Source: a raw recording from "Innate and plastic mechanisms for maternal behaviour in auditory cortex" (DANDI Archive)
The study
Virgin female mice can learn to retrieve isolated pups while co-housed with a mother and litter. The authors imaged calcium in excitatory or inhibitory auditory cortex neurons during tones, pup distress calls and calls morphed in tempo, to ask how much call sensitivity is innate and how experience and oxytocin shape it.

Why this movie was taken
It is one of many unedited recordings made to compare cortical responses across stages of co-housing; nobody chose it for what it shows. Mouse NV25 (C57BL/6), a co-housed virgin female tested for retrieval every 12 h, is imaged in vivo 24 h after first retrieving pups. Two-photon imaging shows a calcium indicator (not named) in inhibitory neurons; a cell brightens as calcium rises with firing. Pup calls with changed inter-syllable interval were played; sound times are not stored, so brightening cannot be tied to a given call. One grey panel, 232 frames about 0.26 s apart, 0 to 59.14 s, from raw frames 809-1042 of 2020. Running mean of 3 frames (0.8 s) and slight smoothing blur fast changes; fixed contrast, enlarged 1.5-fold. Motion and bleaching are not corrected. Scale not recorded; orientation may be rotated or mirrored.

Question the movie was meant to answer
Do inhibitory neurons in auditory cortex change their calcium signal while tempo-morphed pup calls are played, and if so which cells and when?

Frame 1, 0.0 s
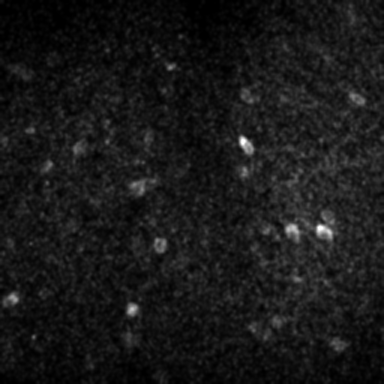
The inhibitory neurons of auditory cortex are a minority population, roughly a fifth of cortical neurons, whose GABA release sets how strongly and how precisely in time excitatory cells answer sound. Only these neurons carry the indicator, which explains the few labelled somata scattered among dark tissue; the unlabelled excitatory cells, glia and vessels fill the gaps. When an interneuron fires, calcium enters through voltage-gated channels and is then cleared over hundreds of milliseconds or longer, so brightness follows recent firing rather than single spikes. The experiment probes whether these cells respond as pup-call tempo is altered, in a virgin that began retrieving a day earlier; other work links such learning to shifts in cortical inhibition.

At this moment a few cells stand out: an elongated soma, two neighbouring somata with a dimmer cell beside one of them, and a compact soma farther away. Several others are barely above the neuropil. One soma forms a clear ring, as expected when the indicator fills cytoplasm but is excluded from the nucleus, usually a sign of a healthy cell. The bright cells may be firing, but a single frame cannot separate high calcium from strong indicator expression or better focus, so this is only the baseline for judging later changes.

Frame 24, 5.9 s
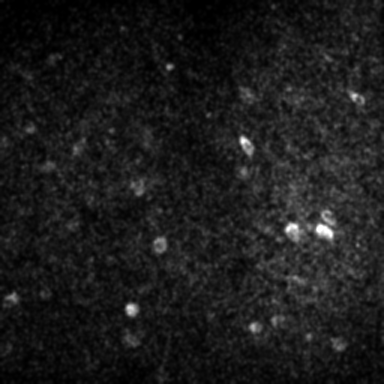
The inhibitory neurons act mostly one by one for the first five seconds, and then several begin to brighten together. The compact soma far from the bright pair is the clearest early case: it peaks near 2.3 s, falls to less than half by 3.6 s and is bright again by 5.1 s. Calcium entry during spike bursts, followed by clearance, would give this time course. One of the two faint cells below the pair follows a similar course, more than doubling by 2 s, fading by 4 s and recovering by 5.1 s, so these two cells may share input. The elongated soma stays close to its starting level.

At 5.9 s the bright pair brightens, having dipped near 3 s, and the neuropil around it rises by about a third at the same moment. Labelled dendrites and axons make up that neuropil, so its rise suggests that much of the labelled network is becoming active at once. The small outline changes in faint cells are no larger than photon noise produces. None of this can be assigned to a call.

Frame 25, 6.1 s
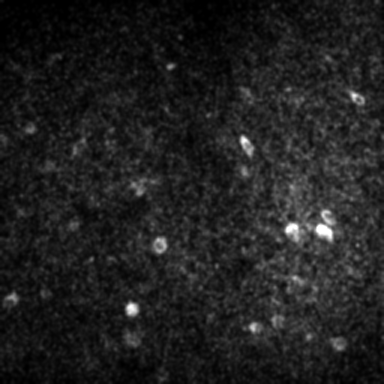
Many interneurons are probably starting to fire together. The ring-shaped cell between the compact soma and the bright pair has nearly doubled in half a second, its cytoplasmic rim brightening around a nucleus that stays dark. The compact soma, the bright pair and the cell touching the pair rise with it, and the neuropil is now about half as bright again as at 5.6 s. Calcium entering somata and processes during a shared volley of spikes would raise the signal this way. Each frame averages about 0.8 s, so the true onset was probably sharper.

The elongated soma and the cell at the field's edge hardly change, which argues against a general gain in signal or a change in illumination. Movement is a weaker explanation, because the tissue does not slide sideways and the ring cell keeps its form. The common input could be a sound, a change in the animal's arousal or spontaneous network activity; nothing here separates these. A smooth decay over a second or two would support firing.

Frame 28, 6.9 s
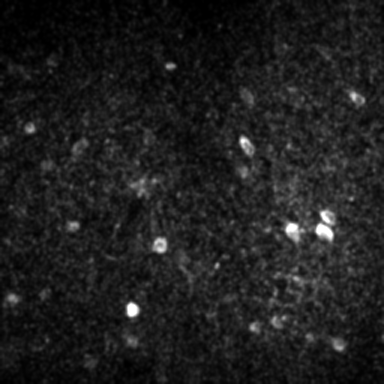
A shared wave of activity peaks across the inhibitory network and begins to subside. The neuropil is brightest near 6.4 s, and the somata peak at about 6.4 to 6.9 s: the ring cell reaches roughly two and a half times its earlier level, the cell touching the bright pair about doubles, and the pair, the compact soma and several faint cells rise too. Fine branching processes show below the pair and beside the ring cell, as expected when calcium fills labelled dendrites and axons.

Movement through the imaging plane explains this poorly. The elongated soma and the edge cell stay nearly level, the field does not slide, and the outlines remain those seen before. The ring cell is therefore a good firing candidate. What drove the wave is unknown. In other mice, brief body twitches with pupil dilation change activity in some auditory cortex neurons, and sounds can trigger such twitches (PMC13326863), so a call, the animal's own state or both could have recruited these cells.

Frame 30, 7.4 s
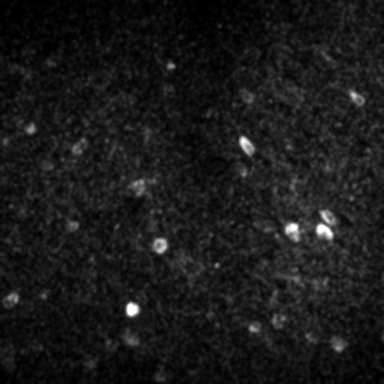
The interneurons are clearing calcium after their shared volley, so most of this half-second change is a fading of signal. The cell touching the bright pair loses over a quarter of its brightness, the ring cell dims by about a seventh, and the pair and the faint soma beyond the ring cell fade with them. The neuropil drops by about a fifth, and the fine processes below the pair and beside the ring cell sink back into it. A rise within a second followed by a smooth fall in many cells is what calcium entry and slower pumping would give.

The compact soma stays near the top of the display range. It may still be firing or clear calcium more slowly, but saturation could hide an early decline. The elongated soma brightens slightly as the others fall, which suggests that it was not part of the wave. The ring cell's rim fades around an open nucleus, supporting the view that it fired.

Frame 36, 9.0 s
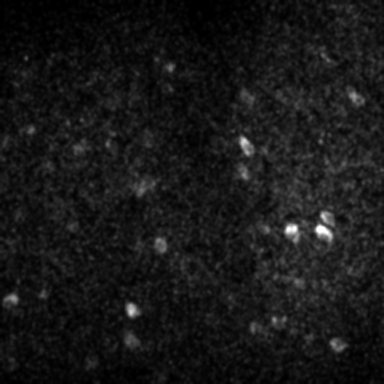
The interneurons finish clearing calcium from the shared wave. The ring cell fades steadily and is back at its starting level by 9.0 s, about two seconds after its peak, while the compact soma falls more slowly to a little over half of its plateau. Pumping calcium out of the cytoplasm as firing slackens would give both curves, with longer firing or slower clearance in the compact soma. One member of the bright pair recovers briefly near 8.4 s as the others fall, so the wave's end is not uniform.

A brief tissue movement probably follows, from about 8.7 s. The elongated soma dims by about a fifth while the faint cell beside it brightens, and the field slides very slightly, as if the plane had moved from one cell into the other. This may exaggerate the last part of the compact soma's fall. It does not explain the smooth decay that came before, because the ring and compact cells were already well down.

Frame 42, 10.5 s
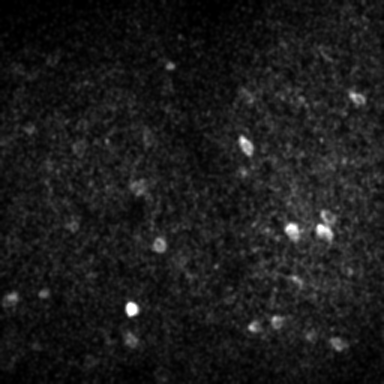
The compact soma probably fires again: its signal climbs from about 9.2 s, nearly doubles and reaches the top of the display range by 10.5 s, as expected if calcium entry during a new spike burst outpaces clearance. It is not alone. The two small somata below the bright pair gain signal, the left one roughly doubling, the ring cell rises by about half from its resting level, one of the bright pair recovers, and the neuropil brightens slightly. A second, weaker wave of shared activity is therefore more likely than a response confined to one cell.

Part of the recovery is mechanical. The elongated soma regains the fifth it had lost and the cell beside it fades, as the brief tissue movement reverses. That movement had little effect on the size of the ring cell or the small somata, so their rises are better explained by calcium.

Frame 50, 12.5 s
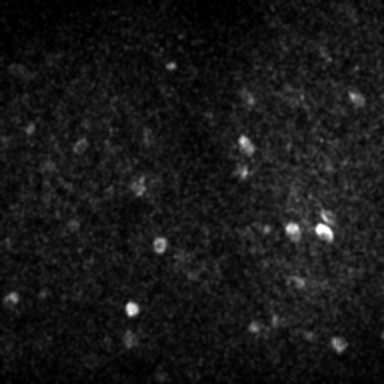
The compact soma has probably ended its burst and begun clearing calcium: it holds near the top of the display range until about 12 s, then falls by 12.5 s. The two small somata below the bright pair peak earlier, near 10.8 s, and then fade, the right one to half by 12.5 s. A common rise with different falls suggests that the weaker shared wave held the compact soma active for longer, or that it clears calcium more slowly. Saturation hides when its decline really began. The ring cell stays above its resting level to the end.

The bright pair diverges, one soma brightening to a peak at 12.3 s while the other dims, which could be separate activity. A brief tissue movement probably begins around 12 s and complicates this: the elongated soma dims while the cell beside it brightens, the same exchange as near 8.7 s. The last fall in the pair's dimmer soma coincides with it.

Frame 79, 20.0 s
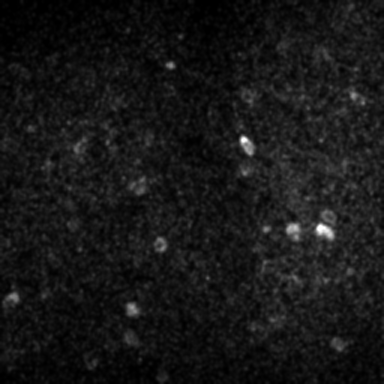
The compact soma probably fires two more bursts. It falls to about half by 13.3 s, returns to near the top of the display range at 16.4 s, drops by 17.4 s, rises again to a lower peak at 18.4 to 18.9 s and is low by 20.0 s. The ring cell stays dim at the 16.4 s peak, so a shared gain in signal is unlikely. Repeated rises in this one interneuron suggest intermittent firing, with calcium cleared between bursts.

The lower peak is partly shared: one of the bright pair brightens by nearly half from its level at 17.4 s, the elongated soma by about a quarter, and the neuropil by about a fifth, which points to weak common input. The two small somata below the pair lose signal overall and are faint by 20.0 s, as expected if they fall quiet. Movement matters mainly at the start, when the elongated soma is dim at 12.8 to 13.1 s and then recovers. That recovery is therefore not evidence of firing.

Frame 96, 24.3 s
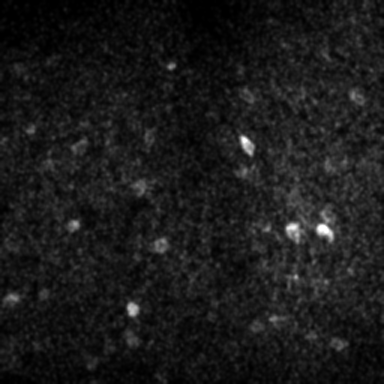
Two interneurons probably begin firing near the end of this interval. The compact soma drifts down to a low level by 23.6 s, after a small rise near 21 s, then brightens within roughly 0.7 s. A previously faint soma on the far side of the ring cell from the bright pair also stands out by 24.3 s, after a weaker, passing rise near 21.5 s. Calcium entry during a spike burst could produce both late rises, and shared input could explain their timing.

The neuropil rises slightly at the same time, while the ring cell, the bright pair and the elongated soma change little. The recruitment is therefore narrower than in the earlier wave. Movement is a poor explanation, because the field does not slide and the elongated soma does not exchange brightness with the cell beside it. Whether the two rises decay smoothly will help to show how long each cell fired.

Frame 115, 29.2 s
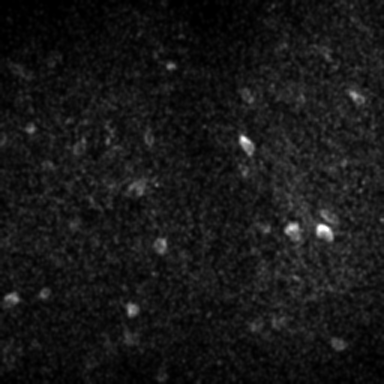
The faint soma on the far side of the ring cell now looks more like a cell that fired and then cleared its calcium. Its signal peaks at 24.6 s, fades to half by 26.6 s and is almost lost in the neuropil by 29.2 s, without rebounding when other cells do.

The compact soma peaks with it but does not share its decay. It dims by 25.6 s, rises again at 27.6 s and then falls, which weakens the idea of lasting common input. A small soma beside the edge cell emerges at 27.1 s, reaching several times its resting level, and fades over about a second; the edge cell and one small soma below the bright pair brighten with it. A few neighbouring interneurons therefore probably fired together briefly.

A short tissue movement comes just before. At 26.6 s the elongated soma and the bright pair dim together, then recover by 27.6 s. The small soma peaks as they recover and decays afterwards, so movement alone does not explain it.

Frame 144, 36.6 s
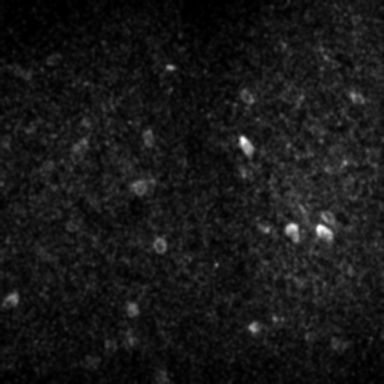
The compact soma has probably gone quiet and cleared most of its calcium. It drops by 30.5 s, is faintest near 34 to 35 s and recovers only modestly by 36.6 s, so its intermittent bursts give way to about six seconds without a comparable peak. The small soma beside the edge cell is lost by 30.5 s and does not return, while the edge cell stays slightly raised. That fits a brief shared episode ending. The ring cell shows no transient, and the neuropil is at its flattest, so the inhibitory network as a whole seems quiet.

From 34.8 s the tissue moves. The field slides slightly, the elongated soma dims by nearly a third, the bright pair and the ring cell dim with it, and faint spots beside them emerge; the bright cells then recover gradually. One of the two small somata below the pair brightens several-fold from 35.3 s and peaks near 36.1 s, while its neighbour changes little. It may have fired, but the overlap with this movement leaves that unproven.

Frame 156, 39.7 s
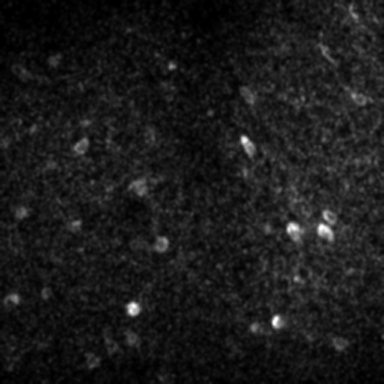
The brain moves, and at the end of this movement several interneurons begin to fire. The field slides by about a seventh of a soma's width at 38.7 s and is mostly back by 39.7 s. Over the same second the small soma on the right below the bright pair more than doubles, having brightened only modestly before, and the compact soma ends its quiet spell with a rise of similar size. Their onsets are too close to order. Calcium entering faster than it is cleared would give these rises; a sideways slide would not.

Other cells join. The cell touching the pair brightens by 38.9 s, a faint soma farther out beyond the ring cell has emerged by 39.7 s, and the neuropil climbs slightly, so this may be the start of another shared wave. The elongated soma instead dims a little, which the movement probably explains. In other mice, body twitches accompany activity in some auditory cortex neurons (PMC13326863), so arousal or movement could be the drive here, as could a sound.

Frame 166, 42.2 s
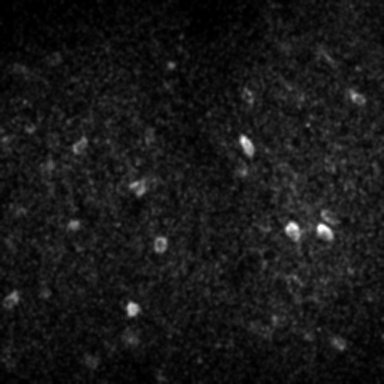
A second broad wave of activity passes through the inhibitory network. By 40.2 to 40.7 s the compact soma is near the top of the display range, the left member of the bright pair has risen by about a third, and the soma beyond the ring cell, a fainter one farther out and the cell touching the pair are all bright, with raised neuropil. The elongated soma mostly recovers from its dip, and the ring cell gains little, so the recruited cells partly differ from those of the first wave.

The cells then fall at different times. The small soma below the pair halves by 41.0 s, ahead of most others, as clearance after a brief burst would give. The compact soma declines from 40.2 s, dims quickly by 41.7 s and shows a small second rise at 42.2 s, shared with the soma beyond the ring cell. That second rise suggests renewed firing rather than one smooth decay. The field is nearly still again, so movement explains little of this.

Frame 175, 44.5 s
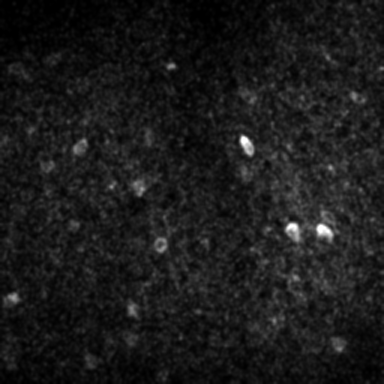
The compact soma is probably finishing its activity and clearing calcium. After its small second rise it is still fairly bright at 42.5 s, falls most steeply to about 43.5 s, and then stays near a low level. Slowing removal as cytoplasmic calcium nears rest would give this curve. The soma on the far side of the ring cell, which rose with it at 42.2 s, halves over the same second, so its fade also fits clearance. The small soma below the bright pair stays at its resting level.

A different set of cells brightens as these fall. From about 44 s the elongated soma gains roughly a fifth, the left member of the bright pair about as much, and the neuropil about a quarter. A mild rise in shared activity explains this better than movement, because the field stays still and all three rise together. It suggests that the elongated soma follows other input than the compact soma.

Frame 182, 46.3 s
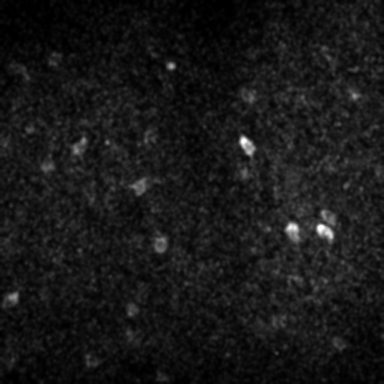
The elongated soma probably fires and clears its calcium, giving its clearest transient so far. It keeps climbing to a peak at about 45.1 s, nearly a third above its level at 43 to 43.5 s, and loses most of that gain by 46.1 s. The bright pair and the neuropil, which began to rise with it, are already falling as it peaks. A short burst in this cell, outlasting a mild rise in shared activity, would give that order.

Movement does not explain it well: the field stays still, and the cell beside the elongated soma does not take over its brightness as it did in earlier movements. The ring cell and the cell touching the pair change by no more than their usual fluctuation. The compact soma and the small soma below the pair drift down toward their quiet levels, so the input that reached the elongated soma apparently did not reach them.

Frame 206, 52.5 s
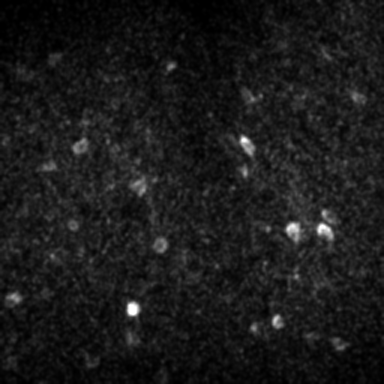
The small soma below the bright pair and the compact soma probably fire again, repeating their pairing from 39.7 s but with staggered onsets. The small soma leads: it is still faint at 49.2 s, more than doubles by 49.9 s and peaks near 51 s, then is dimmer by 52.5 s around a dark notch. The compact soma, almost lost at 49.4 s, starts to rise at 50.4 s, about a second later, and stays at the top of the display range from 51.5 s. That lag is too long for a single common volley to reach both cells directly, so each probably follows its own input within a more active network.

Several fainter cells join after the small soma, including its left neighbour by 51.2 s and the soma beyond the ring cell by 51.7 s. The neuropil rises briefly at 49.2 to 49.7 s, just before. The elongated soma does not rise, so a general gain in signal is unlikely. The tissue moves very little, and movement would not explain rises that follow one another.

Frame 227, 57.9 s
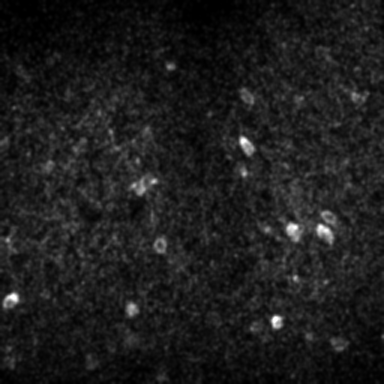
Three groups of interneurons probably fire in turn. Near 53 s the soma on the far side of the ring cell doubles and then fades to its earlier level by 55 s; the edge cell brightens briefly with it, as does the neuropil on their side of the field. A patchy labelled cell above the ring cell rises too and stays bright for about three seconds. Near 55.8 s the ring cell gains about a third and then settles.

The largest event comes last: from 56.6 s the edge cell more than doubles within about 1.3 s, and the neuropil on its side rises by over a third. Its nucleus stays dark, as expected when calcium fills the cytoplasm, and the elongated soma and the bright pair do not change with it, so movement is unlikely.

The compact soma ends its plateau after 54.3 s and clears to a moderate level. The small soma below the pair regains its brightness by 53.3 s and stays mostly high with dips, so its dimming at 52.5 s did not mark a finished, brief burst as I suggested.

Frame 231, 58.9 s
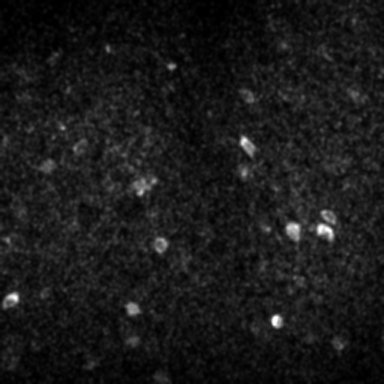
The edge cell peaks and begins to clear its calcium. Its signal is highest at 58.1 s and has fallen by about a fifth by 58.9 s, while the neuropil on its side of the field fades alongside. A fast rise and slower fall, shared by a soma and the processes around it, fit a burst of firing better than movement, so my suggestion that this cell was starting to fire is strengthened.

The small soma below the bright pair reaches its highest level of the movie at 58.1 s and dips only slightly, consistent with continued firing or slow clearance; its faint neighbour sinks toward the neuropil. The compact soma holds a moderate level, so its last burst has not resumed. The ring cell and the bright pair change by no more than their usual fluctuation, and the elongated soma dims slightly. No further burst stands out over this second.

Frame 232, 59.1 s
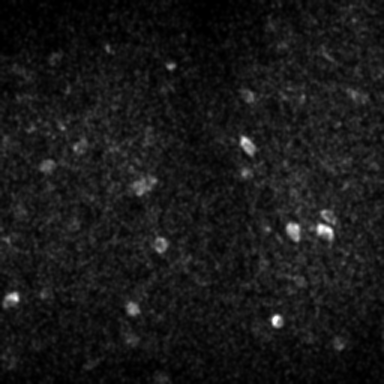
The interneurons show no new burst in this last quarter second, and the changes mostly continue the clearing already under way. The edge cell, the neuropil on its side and the patchy labelled cell near the ring cell all dim a little further. The small soma below the pair stays bright around its dark notch, probably an off-centre nucleus, and the compact soma keeps a moderate level.

Over the whole minute, activity takes two forms: separate bursts in single cells, and waves shared by many, strongest at 6.4 s and again near 40.4 s. The compact soma is the best candidate for repeated firing, followed by the small soma on the right below the pair, the soma beyond the ring cell and the edge cell. The bright pair took part in the first wave, its left member in the second, and the elongated soma had its own rise near 45 s, so none of these cells is simply static. Brief tissue movements occurred, but the outlines are stable over the minute. Without sound times, none of this shows tuning to call tempo.

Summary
Auditory cortical interneurons release GABA, controlling how strongly and when excitatory cells answer sound. Firing lets calcium in quickly and pumps clear it more slowly, so the indicator reports recent firing. Here interneurons probably fired both in separate bursts and in shared waves.

The strongest wave began at 5.9 s and peaked at 6.4 to 6.9 s: 12 of 22 measured somata rose, the neuropil rose by about half or more near the bright pair, and the signals decayed over about two seconds. A weaker wave followed at 10.8 s (7 somata), and a broad one at 40.4 s (10 somata) began as the tissue slid sideways and returned.

Between waves, the compact soma brightened at 2.3, 5.1, 16.4, 18.4, 24.6 and 27.6 s, was quiet from about 30 to 38 s, rose in the 40 s wave and plateaued from 51.5 to 54.3 s. The small soma on the right below the pair rose at 39.7 s, halved by 41.0 s, then rose at 49.7 s and was mostly bright to the end. The soma beyond the ring cell rose near 6.7, 24.6, 40.5 and 53.3 s, the elongated soma at 45.1 s, and the edge cell at 58.1 s. Brief tissue movements (about 8.7, 12.8, 26.6, 35 and 38.7 s) dimmed or shifted cells, but outlines stayed stable over the minute.

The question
The movie answers it partly. Some inhibitory neurons very probably changed their calcium signal, and the times are listed above. The best evidence is the 6.4 s wave, in which many cells and the neuropil rose together while the elongated soma and edge cell stayed level and the field did not slide. The compact soma, the small soma and the edge cell give the best single-cell cases. Comparing 44.5 s with 59.1 s shows the small soma go from almost lost to among the brightest cells. Without sound times, the movie cannot show that calls drove these changes or that tempo mattered. Similar shared rises occur in two other recordings of this mouse, one made before she retrieved and with pitch-shifted calls, so the waves are not specific to tempo-morphed calls or to retrieval. Movement limits certainty for rises that begin near 35 and 38.7 s.

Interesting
1. The waves could be responses to sound, shifts in arousal, or both. In other mice, twitches with pupil dilation are represented in auditory cortex and can be triggered by sound (PMC13326863), and arousal can raise or lower activity in individual auditory cortex neurons (PMC10216262). I am fairly sure the 6.4 s wave is activity, but do not know its cause. Stored sound times with whisker and pupil tracking would separate these.

2. The small soma's signal lasted about 1 to 2 s near 39.7 s, but from 49.7 s it stayed mostly high for over nine seconds. It also led the compact soma by about a second near 50 s, when their onsets had been almost together at 39.5 s. They probably share some input without being locked to each other. Confidence is moderate, with only two examples. Longer recordings with simultaneous electrical recording would test it.

3. The elongated soma missed the 6.4 s wave yet rose on its own at 45.1 s. In mouse visual cortex, somatostatin interneurons include a type uncorrelated with the network, whereas parvalbumin and VIP cells tend to be strongly coupled (PMC6557841), so a difference in subtype is one guess. Confidence is low. Post hoc staining for parvalbumin, somatostatin and VIP would test it.

